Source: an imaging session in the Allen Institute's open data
# A slow seesaw in motor cortex, beneath a neuron that moves a water spout

For 35 minutes a thirsty mouse earned water with one neuron in its motor cortex. The more active that cell was, the faster a spout slid toward the mouth. From the outside, one rewarded trial looked much like the next: the spout arrived and the mouse licked.

The cortex did not treat those trials alike. Two small groups of cells took turns accompanying the spout's arrival, and one group often kept the job for a minute or more. The changeover had a direction. After a burst lasting about a second the job would pass to the first group, and over the next half minute the second would creep back. The task asked for none of this.

The neuron in charge of the spout had its own history. Its output sagged in the first minute and had climbed back about threefold by the seventh. It lost that gain within one trial, and only partly recovered it. All measurements below come from this one session in one mouse. Results from other work, and guesses, are marked as such.

## The circuit and the task

The cells lie 122 µm deep in primary motor cortex, near the top of layer 2/3. This layer is known to combine input from sensory cortex, premotor cortex and thalamus, and to excite the deeper neurons that command movement. The mouse, a nine-month-old female, carried a gene for the calcium indicator XCaMP-G, which brightens when a neuron fires. A field about 1 mm wide was imaged 58 times a second and yielded 665 usable cells. Their type is not recorded, nor is the amount of earlier training, and licking was the only movement measured. Activity is given as a percentage of a cell's baseline fluorescence.

After 103 seconds of rest and a three-trial false start, the mouse performed 183 trials. Each began with a tone. Whenever the chosen cell, the conditioned neuron, shone above a fixed threshold, the spout advanced, usually within about 40 ms. The threshold lay so near the cell's resting level that even imaging noise nudged the spout along. Covering 7 mm within 10 seconds earned water, released at the next lick. The spout withdrew 3 to 14 seconds afterwards, later when the cell stayed active.

The cell's mean excess over threshold during trials is called its drive here. The drive needed for success was raised in steps, with one easing, from 3% to 21%. The mouse succeeded on 151 trials.

In other work on this task, the conditioned neuron increased its activity within tens of trials while most other cells changed little, and local connections changed with learning (Daie and colleagues, 2026, preprint).

## Two groups of cells take turns

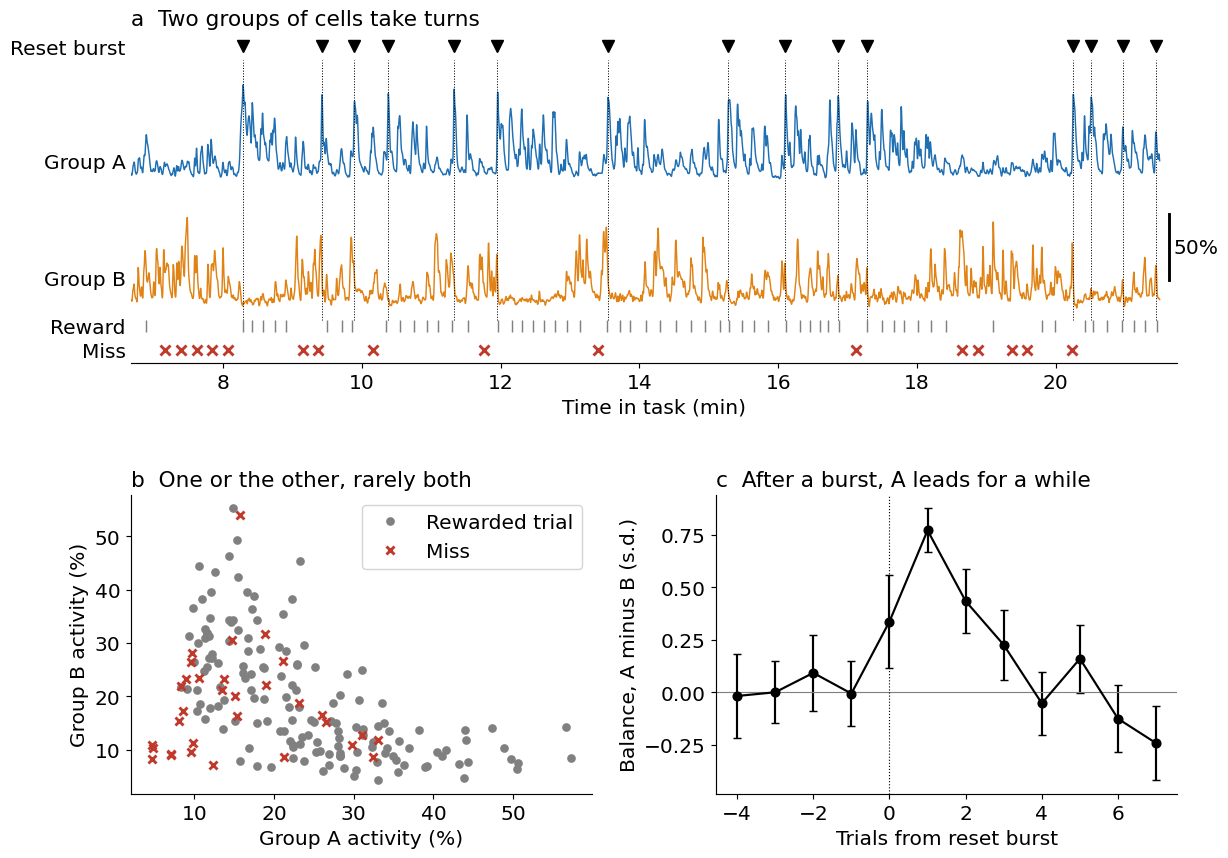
Group A, 35 cells, and group B, 11 cells, were both active in the seconds around the spout's arrival, but rarely strongly on the same trial (panels a and b). Each was about twice as active on its own trials as on the other's. Randomly drawn groups rose and fell together from trial to trial, with a correlation near +0.47. Groups A and B, when picked from one half of the session, correlated at −0.56 and −0.59 in the other half. Their seesaw accounted for about 5% of the field's variation between trials.

What set it apart was its memory. Another pair of groups was even more strongly opposed, but its balance barely carried over from one trial to the next (correlation 0.13). The graded balance between A and B carried over at 0.48 and faded within about four trials. Seventeen runs of five or more trials on one side covered 132 of the 183 trials. The alternation began in earnest only at trial 45. Group B led on 40 of the first 44 trials, and from then on group A led on about 60%.

The tongue did much the same in both states, 3.8 against 3.7 licks per second around reward. A shift of focus is an unlikely cause, since the cells' quiet-time brightness differed by only 1–3% while their responses doubled. The opposition was weaker but still present (−0.26) with the glow of surrounding fibres, the neuropil, left in the signal. The groups also seem intermingled: judging by the neuropil they shared, five of the 11 B cells had an A cell close by.

It is tempting to call A the winning strategy. From trial 40 on, the mouse succeeded on 90% of A trials and 60% of B trials. But group A fires as the spout arrives, so success could produce that link as easily as follow from it. The balance on one trial predicted neither the next trial's outcome (correlation 0.07) nor the conditioned neuron's activity on it (0.00).

## A one-second burst marks a reset of the balance

Thirty-two times, seven cells outside both groups fired together in a burst about 1.2 seconds wide, and group A fired with them. These were large events for the whole field, raising activity in 303 of the 665 cells. All but three came within three seconds of a trial's end.

When group B led before such a burst, group A led after it in 14 of 17 cases. Across three-trial stretches without a burst, the same reversal happened in 4 of 52. Group B dropped to about half its usual activity for ten seconds and was still depressed 20 to 30 seconds later. The balance took three or four trials to return (panel c). The result was a sawtooth, with abrupt moves toward A and gentler slides back toward B.

Sheer size did not give a burst this aftermath. The balance moved toward A after 23 of 31 reset bursts, but after only 11 of 31 other, equally large surges of the population. The effect was clearest in the first half of the session (13 of 14). It was weaker in the second (10 of 17), when A was often ahead already. It was also weaker, 7 reversals in 12, when the cells marking a burst were picked from the other half of the session.

Resets were somewhat more common on the trial after a miss than after a reward, 32% against 17%, a difference that could be chance. They did not improve the following trial, which succeeded 68% of the time against 81% otherwise.

The state showed in the cortex even between trials. In the second before the tone, the balance already foretold the balance at that trial's end (correlation 0.64), whether or not the mouse was licking. The spout's arrival thus amplified a difference that was already there.

My guess is that the seesaw reflects posture. The burst would be a quick repositioning of a forelimb or the trunk. The new position would favour one group, both while waiting and in the next effort, and the body would then gradually settle back. Layer 2/3 of mouse motor cortex is known to encode the same limb movement differently in different contexts (Omlor and colleagues, 2019). Two local assemblies that inhibit each other and slowly tire could also alternate. Without a record of the limbs, this session cannot decide between the two.

## The conditioned neuron rose nearly alone

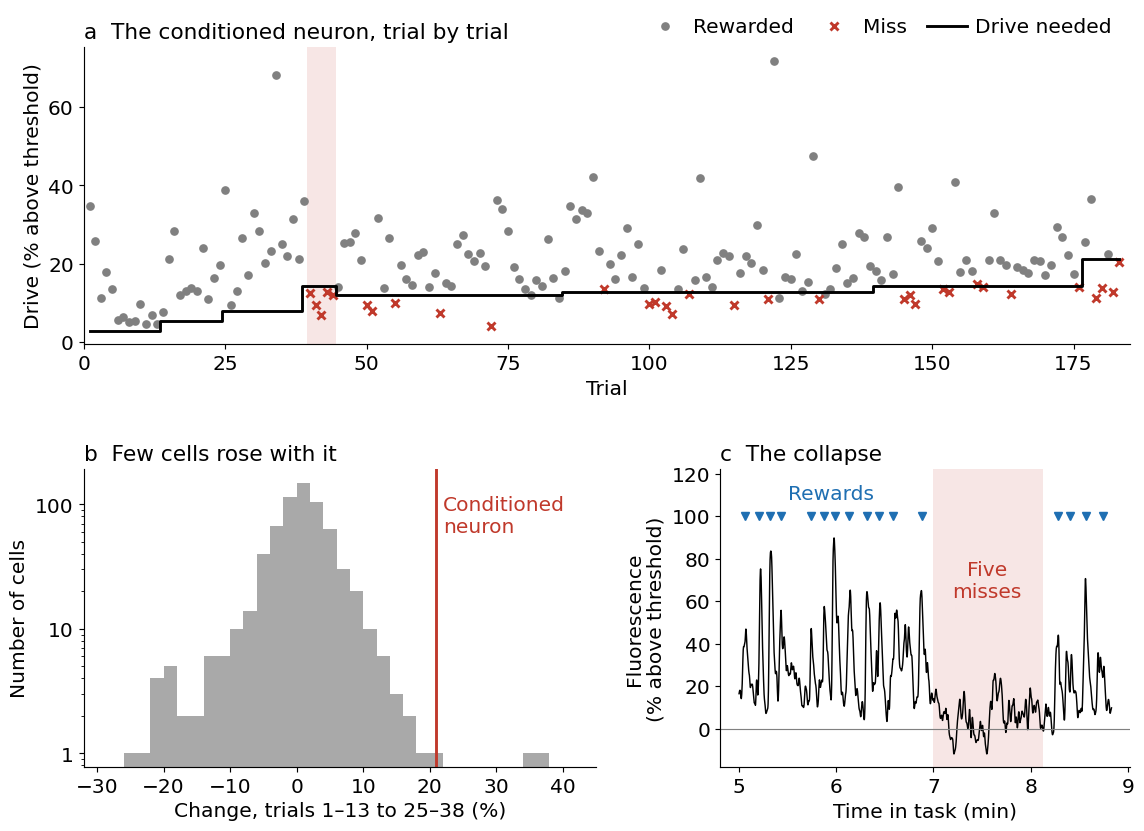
Over the first 38 trials the task became 2.8 times harder, and the conditioned neuron kept pace (panel a). Its drive, averaged over all the time spent in trials, climbed from 8% in trials 1–13 to 14% in trials 14–24 and 24% in trials 25–38. No trial was missed, and the median time to bring in the spout fell from 4.3 to 3.1 seconds.

The rise was selective (panel b). The cell's mean fluorescence grew by 21% of baseline, the fourth largest increase among the 665 cells, while the median cell gained 1%. Its bursts doubled in frequency, from 2.9 to 5.7 per minute. The floor between bursts also rose, by 13%, while that of its nearest neighbours moved about 1%. The cell thus seems to have gained a steady background of firing that lasted through the pauses between trials. Extra sustained input, or less inhibition, would have that effect.

This resembles the published learning, but two facts argue against a newly acquired ability. First, the cell had been almost as active before. Counting the pauses too, its drive was 27% in the false start and 26% in the first three trials. It sagged to 10% over the next ten trials and then climbed to about 30%. Second, the opening task was so easy that the cell's resting signal would have won every trial. One reading is that the cell relaxed when little was required and returned to an available level as the demand grew.

## The gain vanished in one trial

At trial 39 the required drive jumped from 8% to 14%. The cell had been delivering 24%, so it needed only to carry on. It did so once. Then, on trial 40, before any reward had been missed, its bursts stopped and its floor sank to the starting level (panel c). Drive averaged 11% over five consecutive misses. Only one cell in the field lost more activity.

For 68 seconds the cell produced no large burst. Group B led throughout, but it had also led on 13 of the 14 trials at the cell's peak, so the seesaw does not explain the collapse. The spell ended on trial 45 with a reset burst, just after the task had been eased slightly.

A change that disappears so fast looks more like a state the circuit must maintain than like strengthened synapses, although it does not exclude them. About three quarters of the cell's bursts peaked within two seconds of a trial's end, often after the spout had arrived, so they may follow success as much as cause it. One guess is a feedback loop, in which a briskly approaching spout evokes the very effort that excites the cell. Slowing the spout would break that loop.

The mouse won 112 of the remaining 139 trials, on a drive of 17–19%. The spout now crept in, covering a median of only 21% of its path in the final second. In the published sessions most of the travel came in that second.

The steady drive hides a decline. The cell's bursts thinned from 3.6 per minute after the collapse to 1.5 in the last 44 trials. Meanwhile the whole field slowly brightened by about 9%, and the apparatus counted any brightness as activity. If the cell brightened in proportion, its true late drive was about 11%, the same as at rest and below what success required. If it merely picked up the extra glow around it, the figure was about 17%. Drift may therefore have paid for anything from a few of the late rewards to most of them.

## Its bursts belong to an ensemble already present at rest

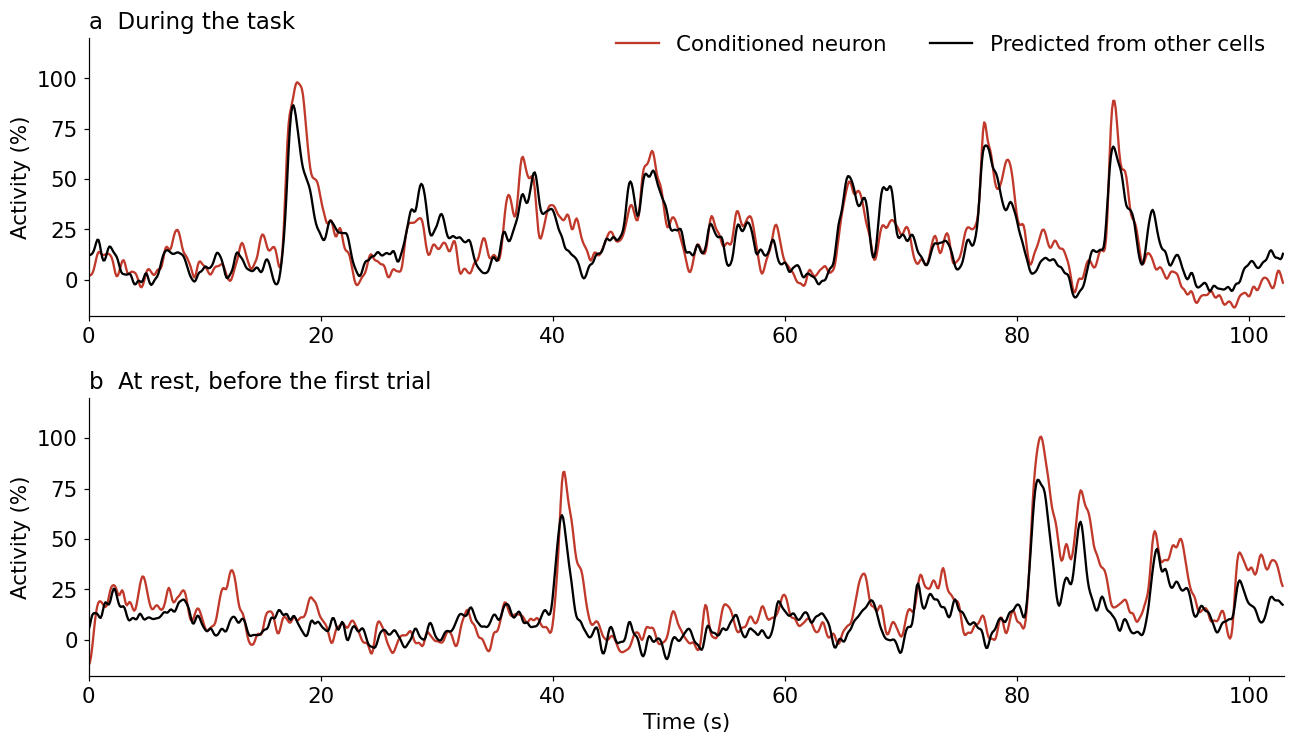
The slow rise was nearly private, but the cell's individual bursts were shared. Twenty-eight cells beyond its immediate neighbourhood correlated with it above 0.4, against 0.05 for the typical cell. Together, the other cells predicted 61% of its moment-to-moment variance in held-out stretches of the task (panel a). Licking predicted only 15%, as did the average neuropil signal.

This partnership existed before the day's first trial. The relationship found during the task predicted the cell's activity at rest with a correlation of 0.87 (panel b), although that period held only four large bursts. Its partners were as tightly coupled to it at rest as at work, 0.50 against 0.48. The pattern of correlations across all active cells was also similar in the two conditions (0.58), at the low end of the agreement between stretches of the task itself (0.58–0.78).

The partners did not share the early rise, gaining a median of 0.5%. Yet 27 of the 28 lost activity during the collapse, partly perhaps because there was nothing to drink. The conditioned neuron thus appears to receive two things: bursts common to a standing ensemble, and a slower bias more nearly its own.

The ensemble probably accompanies some bodily effort. Half of the cell's 20 largest bursts coincided with resets. Of all its bursts, 74% fell within half a second of a lick, although such moments made up only 36% of the time. But the cell was not simply following the tongue, for it did not rise during 27 extra bouts of licking between trials.

## Licking organises the field more than the tone or the water

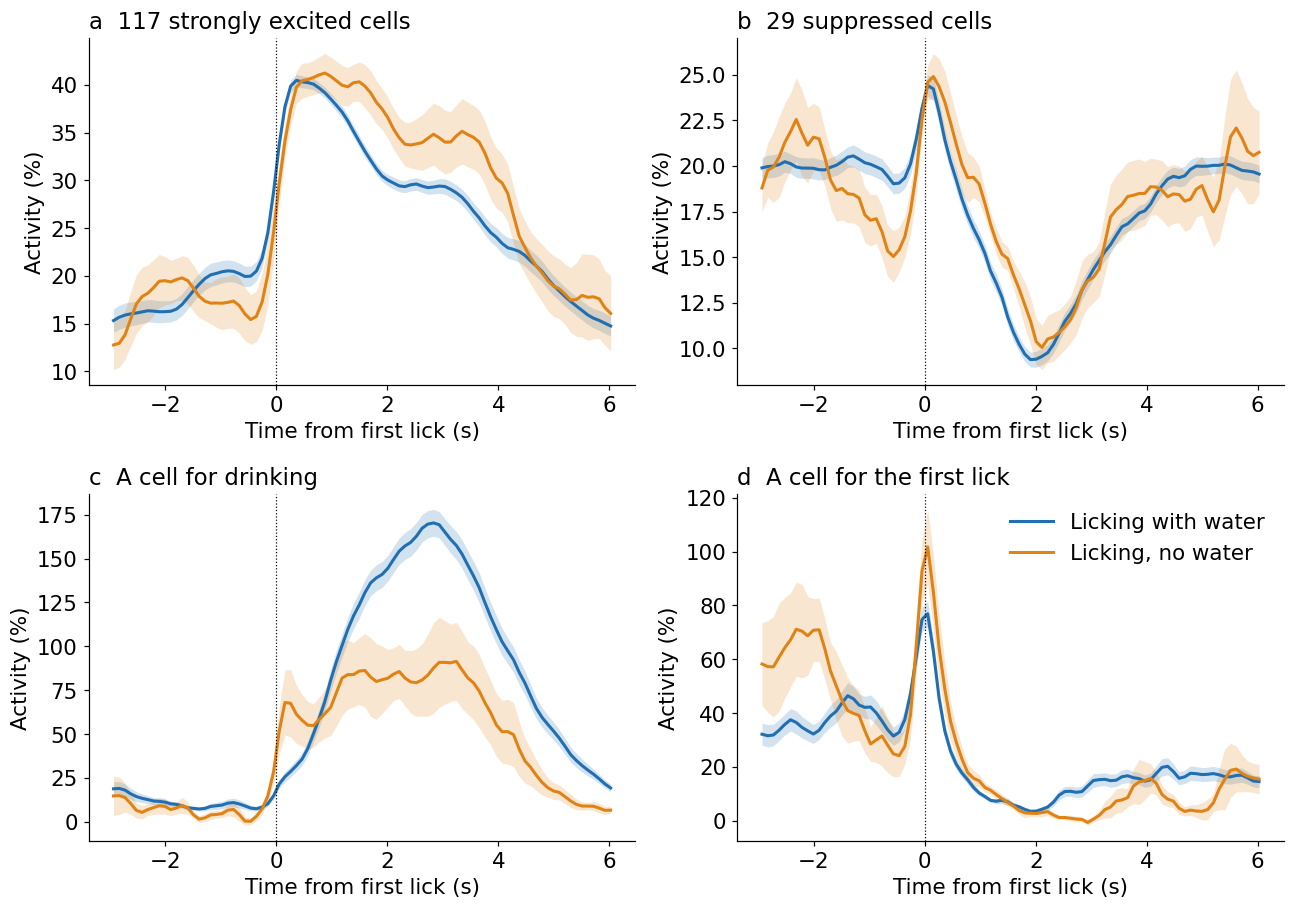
The mouse typically first touched the spout while it was still 1.5 mm short, 0.7 seconds before water came. At that moment 418 cells, 63% of the field, increased their activity, or 45% under a stricter allowance for neuropil. Most increases were small, but 117 cells gained more than 10% (panel a).

Near misses separated the act from its reward. On 13 of them the mouse licked a dry spout at length. The pattern of responses across cells was almost the same as with water (correlation 0.87), and stayed similar (0.81) one to three seconds into the bout, when a rewarded mouse was drinking. Water, if anything, ended the activity sooner: about two seconds into a bout, the strongly excited cells stood at 30% with water and 36% without. Only two cells clearly preferred water and eight preferred its absence, although so few dry bouts would miss modest preferences. Most of what looks like a reward response here probably reflects the movements of going for the spout and the sensations they cause.

The starting tone excited just three cells. The withdrawal of the spout, three quarters of a second earlier, excited 37 even when the mouse was not licking, and they reached half their peak in about 0.15 seconds. The moving spout may have been the effective start signal, leaving the tone with little to add, although the fading response to it could also hide weak responses to the tone.

## Cells that quieten, and two specialists

A minority went the other way during sustained licking. Activity fell in 118 cells once neuropil was subtracted. Subtraction can itself create dips, so the cautious count is the 29 cells, 4% of the field, that dimmed even in their raw signal. After a brief rise at the first lick, their mean activity fell to half its earlier level, reaching bottom at 1.9 seconds (panel b). Twenty-four of them also fell during dry licking. These cells are evidently active while the mouse waits. Local inhibition recruited by the licking population could suppress them, or they may lose the input from some exploratory movement that stops during drinking.

Two cells marked opposite parts of the act with unusual clarity. One responded to all 151 rewards, with a median peak of 214% about two seconds after delivery (panel c). It stayed quiet on 13 of the 14 misses without licking. Dry licking drove it about 60% as strongly, so it probably follows mouth movements that drinking intensifies.

The other fired in sharp pulses (panel d). These came when the spout withdrew and at the first lick of 45% of bouts, about twice as often as at a moment two seconds earlier. It pulsed about 18 times a minute while the spout approached, and nearly as often at rest, but only once a minute during sustained licking. It behaves like a cell for the start of a facial movement, such as a whisk or a sniff, that is shut off once rhythmic licking takes over. That identity is a guess.

## What the session suggests

This patch of cortex worked on at least three time scales. Over a second or two, about half of its cells followed the act of going for the spout. Over tens of seconds, a slowly changing state, visible even between trials, foretold which of two small groups would join in. Over minutes, one neuron's background activity sagged, rose with demand and then gave way. The reward count showed little of this. It was perfect when resting activity would have sufficed, and it stayed high while the neuron's bursts were fading.

